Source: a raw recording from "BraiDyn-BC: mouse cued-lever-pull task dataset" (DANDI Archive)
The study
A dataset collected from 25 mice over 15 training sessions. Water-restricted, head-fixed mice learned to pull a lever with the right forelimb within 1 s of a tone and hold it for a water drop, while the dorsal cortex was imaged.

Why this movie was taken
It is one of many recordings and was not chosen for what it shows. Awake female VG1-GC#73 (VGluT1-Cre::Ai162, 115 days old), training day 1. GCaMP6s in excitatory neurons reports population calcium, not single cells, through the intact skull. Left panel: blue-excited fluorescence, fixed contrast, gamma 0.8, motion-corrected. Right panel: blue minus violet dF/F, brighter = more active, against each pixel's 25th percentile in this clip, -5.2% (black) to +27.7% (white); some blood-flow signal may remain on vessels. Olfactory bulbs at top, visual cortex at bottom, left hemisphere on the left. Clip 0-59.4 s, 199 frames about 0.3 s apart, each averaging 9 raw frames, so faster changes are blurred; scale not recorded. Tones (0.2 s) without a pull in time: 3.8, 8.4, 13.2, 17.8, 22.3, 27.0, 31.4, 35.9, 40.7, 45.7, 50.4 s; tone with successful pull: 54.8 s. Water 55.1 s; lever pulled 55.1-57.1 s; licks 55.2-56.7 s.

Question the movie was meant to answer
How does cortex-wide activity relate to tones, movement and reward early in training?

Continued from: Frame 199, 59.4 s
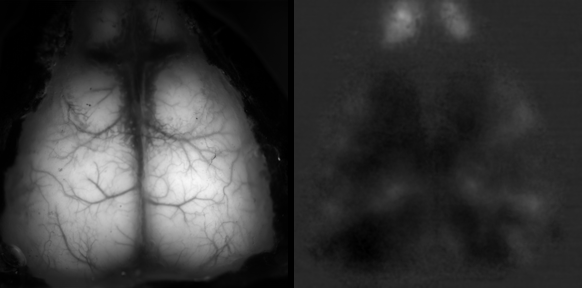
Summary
Excitatory neurons in the dorsal cortex work as coupled bilateral networks, linked by callosal, long-range and thalamic pathways and shifted together by arousal and movement. GCaMP6s shows their summed activity switching irregularly, within 1-2 s, between quiet and active states. Cortex fell silent before any tone (0.6 s), activated after the first (4.2-5.7 s), and collapsed after the third, from visual cortex forward (14.1-14.4 s). Around the fifth, most areas rose together, including presumed limb-trunk cortex (22.8 s), but the rise began before the sound. Similar sensorimotor activation preceded the sixth tone (26.4 s), and surges strongest in right visual cortex began without a cue at 35.7 and 53.4 s. At 29.1 s midline and left whisker-area populations outlasted a collapse, whereas at 44.4 s limb-trunk cells were in paired troughs. In the only successful trial, frontal and anterolateral cells were already active before the tone (54.6 s), and limb-trunk activity rose with the pull (55.2 s) and stayed high until about 57.3 s. By 59.4 s only remnants persisted, with visual cortex deeply quiet on the left.

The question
The movie answers it partly. Tones had no consistent effect: activity rose after the first (4.2 s), but cortex collapsed or stayed quiet after the second, third and tenth (9.0, 14.4, 46.8 s), and comparable surges began without a cue (26.4, 35.7, 53.4 s). Averaged over the eleven unanswered tones, the change was no larger than at random times. Movement is the better candidate for one network: limb-trunk activity, relative to the rest of cortex, tracked the load sensor's body movement (r = 0.94 over 2 s windows; 0.70 without the rewarded trial) and was strongest during the pull. Frontal, whisker and visual swings mostly occurred with little body movement, so internal state or unrecorded whisking is likelier there. There was one pull, and licking overlapped it. Reward cannot be separated, because water came 0.3 s after the tone, during the pull. One day-1 clip cannot show learning.

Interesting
1. The olfactory bulbs often brighten when frontal cortex is quiet or about to be (0.0, 9.0, 37.2 s) and dim when it activates (26.4, 50.7 s; r = -0.54, stronger with bulbs 0.3 s ahead). They also brighten with body movement. In two other recordings of this mouse the opposition appeared only, and more weakly, when the body was still. Sniffing or neuromodulators may drive bulb and cortex in opposite directions. Confidence is moderate for the pattern in this clip, given exceptions (14.4, 22.8 s), and low for the cause. Recording breathing and pupil, then cross-correlating, would test it.

2. Limb-trunk cortex forms a bilateral unit that often outlasts or follows frontal activity (23.4, 36.6, 55.8-57.0 s), and can fall into paired troughs alone (44.4 s). It probably carries body-movement feedback: it also tracked the load sensor in this mouse's resting and day-14 recordings, though it was active once in a still mouse (27.0 s). Confidence is fairly high for the link and moderate for feedback rather than command; paw tracking and passive limb movement could test it.

3. Right visual cortex surges abruptly without cues (35.7, 53.4-53.7 s), while the load sensor reads low. Arousal gain or left-field input could explain this. Head shift was only about 0.16 pixel and raw fluorescence rose by 20-30%, so a neural origin has moderate confidence; in the two other recordings of this mouse the visual areas were nearly matched. The cause stays unknown. Eye tracking, recordings in darkness and a calcium-insensitive GFP control would help.

